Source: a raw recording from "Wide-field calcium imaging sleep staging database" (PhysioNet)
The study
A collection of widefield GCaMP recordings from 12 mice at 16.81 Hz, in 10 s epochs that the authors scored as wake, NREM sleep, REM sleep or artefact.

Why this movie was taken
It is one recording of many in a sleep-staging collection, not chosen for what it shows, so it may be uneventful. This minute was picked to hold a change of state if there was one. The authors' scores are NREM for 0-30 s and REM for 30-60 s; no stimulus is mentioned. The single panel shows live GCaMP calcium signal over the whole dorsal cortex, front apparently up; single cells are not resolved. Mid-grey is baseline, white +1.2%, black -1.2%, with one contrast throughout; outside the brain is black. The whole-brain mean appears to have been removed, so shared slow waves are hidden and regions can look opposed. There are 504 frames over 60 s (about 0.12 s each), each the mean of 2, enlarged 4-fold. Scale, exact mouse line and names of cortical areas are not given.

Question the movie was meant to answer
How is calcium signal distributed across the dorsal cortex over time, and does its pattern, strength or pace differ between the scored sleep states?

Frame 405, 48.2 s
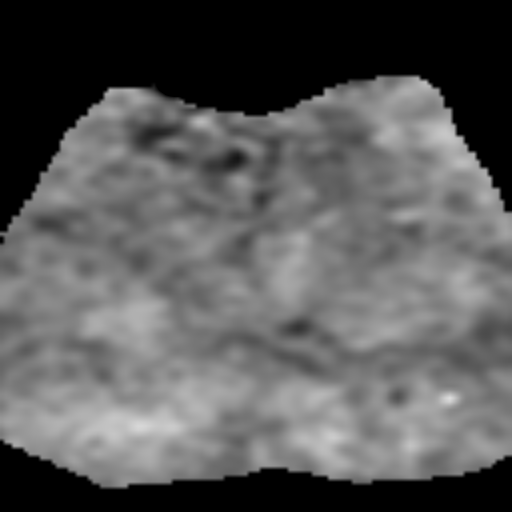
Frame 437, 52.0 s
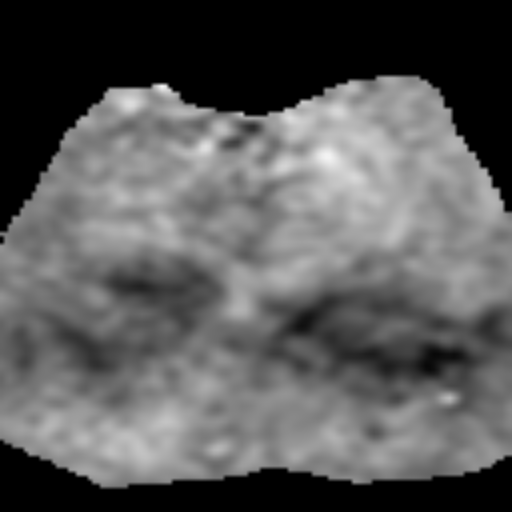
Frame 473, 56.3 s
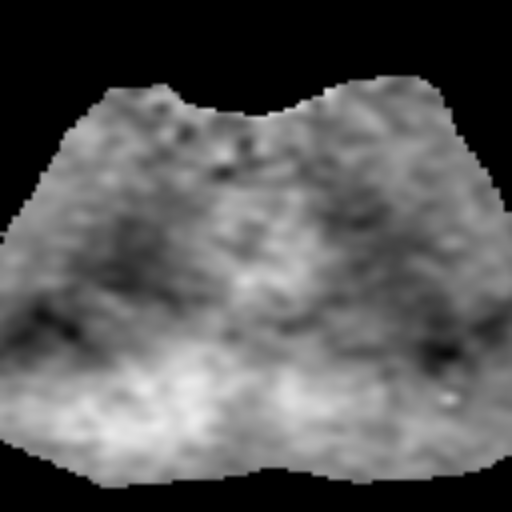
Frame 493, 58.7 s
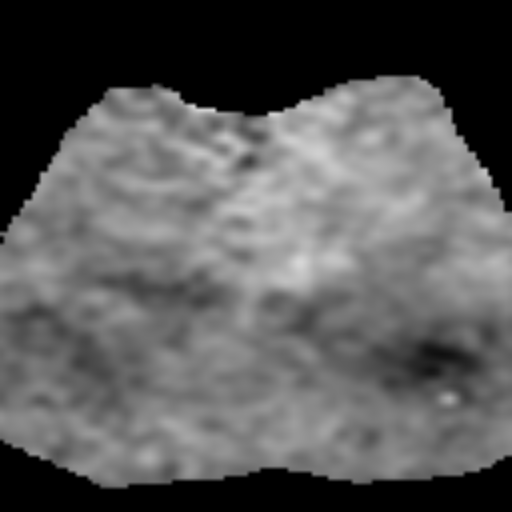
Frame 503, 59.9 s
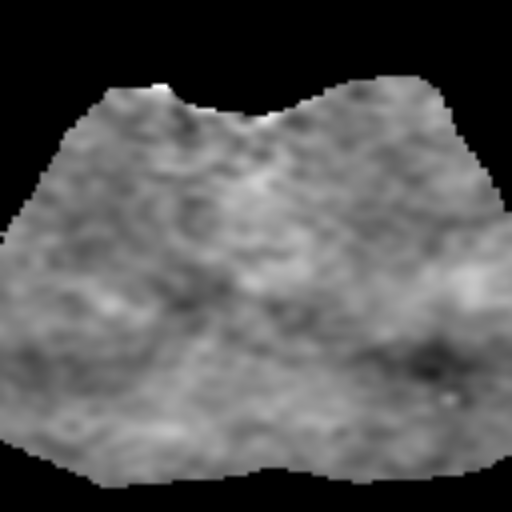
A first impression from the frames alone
A pair of somatosensory patches rises above the mean only in REM, and the same pair returns about 14 s later. Seen: at about 46.2 s a compact patch in the left NREM low-zone territory and a second patch in right lateral cortex are both above the mean. The left patch persists weakly to about 49.5 s. Both sites become quiet by 52-56 s. At 59.9 s a weaker left patch and a right lateral patch reappear at nearly the same places, the right one again farther from the midline. No sampled NREM frame shows this pair; the left site is a low zone throughout sampled NREM. Known: rodents make whisker and limb twitches in REM, and twitches can drive somatosensory cortex. Inference: the patches could be whisker or face cortex driven by bouts of twitching, or internally driven activity replacing NREM quiet. The notes describe each appearance but do not link them as one recurring motif. Inverted blood-volume signal over the same vessels is the main alternative.

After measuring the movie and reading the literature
Paired sensory-cortex brightening is not exclusive to REM
In one mouse, a left and a right patch, probably in sensory cortex, rise above the brain average twice in 30 seconds of REM sleep, but the same two sites also rise together 16 times, more briefly, in that mouse's two other recordings scored as waking or NREM, so the pairing is not a REM signature, although its length here might be.

The claim is that a left and a right lateral patch, probably somatosensory, brighten together only in REM and return, perhaps driven by twitches.

Tests that went against my own reading, or could not be run, come first. I had proposed that an NREM low simply lifts, letting ordinary fluctuations cross zero. Placing this movie's NREM fluctuations on the REM baseline gives joint elevation in 0.4% of frames, against 20% in REM; on the late-REM baseline, 12%, with no run over 1.3 s. So the offset is not enough: fluctuations in this REM bout are also larger and longer. Twitches, blood volume and unsubtracted signal cannot be tested without facial video, reflectance or raw data.

The brightening is real. Both sites are above zero in 8 of 8 frames at 46-47 s and 4 of 4 from 59.5 s; in NREM the left is so in 0 of 252. The two returns fall within about 3 pixels. The left site keeps growing to about 50 s, the right is not weaker at the end, and the second episode is cut off. Joint elevation exceeds circular-shift chance, but two returns do not: surrogates give them 52-88% of the time.

"Only in REM" fails. In two of two other recordings of this mouse, neither containing REM, the sites rise together in 16 runs, 12 in wake and 4 in NREM. Joint time beats chance in fc4 NREM and wake and fc5 wake, but not in fc5 NREM, which shows no coupling. Fast seed maps give bilateral bands in NREM as in REM.

Mean subtraction is unlikely to have created the patches: re-referencing to posterior cortex leaves them almost unchanged. It may still shape zero crossings. Two-frame averaging cannot create seconds-long rises, but a one-minute excerpt chosen for a state change confounds REM with slow drift. A vascular contribution is open: the vessel-like texture is inverted within both patches at 46-51 s. Twitches gain no support: the ramps are slower than NREM rises.

The nearest opened paper, PMC9653484, reports symmetric components, one mainly somatosensory, across sleep and wake; its REM signature is occipital-retrosplenial. PMC7758068 shows strong bilateral blood-volume coherence in sleep. The record is silent and its paper was not found.

Best reading, about 60% and partly inferred: bilateral network co-fluctuation that also occurs outside REM, seen here after the low lifts and with stronger slow fluctuation. What could be new is only longer joint elevation in REM (5.5 s against 3.9 s; compact, 7.9 s against 1.4 s), from one bout in one mouse.

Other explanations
1. Blood-volume or other optical contribution, about 45% as substantial contributor (overlaps with main). For: vessel-like fine NREM texture is sign-inverted in both patches at 46-51 s (r -0.73, -0.68; right -0.72 at 59-60 s), and 68-69% of REM variance is below 0.2 Hz. Texture away from the left patch falls as left rises (r -0.64) but does not invert (amplitude 0.30). Against: left is only -0.18 at 59-60 s; true signal seen through fixed vessel shadows could invert too. Needs reflectance channels; cannot be run.
2. REM prolongs or strengthens joint elevation (not exclusive to REM), about 15%. For: the failed offset test and run lengths above. Against: one REM bout, trend at a state change; fc4 NREM correlation is 0.81, and one fc4 run crossing NREM into wake lasts 3.9 s.
3. Twitch drive, about 8%. For: plausible location. Against: steepest REM rise 0.32-0.47%/s, slower than 0.56-0.70 in the same movie's NREM and 1.2-1.3 for the left site elsewhere. Needs whisker video or EMG; cannot be run. Merged twitches not excluded.
4. A REM-exclusive motif, about 2%. Against: 16 runs outside REM in the same mouse.
5. Mean subtraction creating the patches, about 8%. Re-referencing to the posterior median leaves +0.31/+0.38% at 46-47 s and +0.23/+0.45% at 59.5-60 s; patch-minus-ring contrast is positive too. It may still alter zero crossings and the apparent NREM low; the unsubtracted signal is not available.
6. Pixel noise, <2%.

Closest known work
NEAREST: PMC9653484 (opened, passages): widefield calcium across wake, NREM and REM in mice with global signal removed. Same: largely symmetric patterns; one component (PC2) mainly somatosensory; NREM transiently shows REM-like patterns; facial movements in wake go with somatosensory and motor activation. Differs: REM is dominated by retrosplenial and visual cortex, strongest in phasic REM; somatosensory cortex was more active in NREM, unlike the left site here. No somatosensory pair in REM was seen in the passages read. LEFT AS NEW: only the possible lengthening of this pair's joint elevation in one REM bout.
PMC7758068 (opened, passages): bilateral somatosensory blood-volume coherence at 0.1 Hz is high (0.86 NREM, 0.77 REM) against 0.26 and 0.16 for gamma power. Same: slow bilateral co-fluctuation in sleep. Differs: reflectance and electrodes, no calcium.
PMC6320070 (abstract only, not opened): sleep twitches drive motor cortex in infant rats; differs in age, species, area, method.
PMC12119086 (search opening only, not opened): haemodynamic occlusion contaminates widefield fluorescence.

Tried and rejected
Baseline offset as the whole explanation: rejected by a check. Mean subtraction as sole cause: not supported by a check. The full-frame template was dominated by the static front-back pattern, so band-limited, state-mean-removed and patch-minus-ring versions were used. The first texture test could pass the patch itself, so it was redone finer and away from the left patch; a check's last lines failed and were rerun. Of 100 random left-right posterior disc pairs, 5 match this pair's REM time with none in NREM, so the sites were noticed partly because they are extreme. Cross-mouse matching by eye was too loose to count. Twitch searches gave no adult-mouse widefield result.

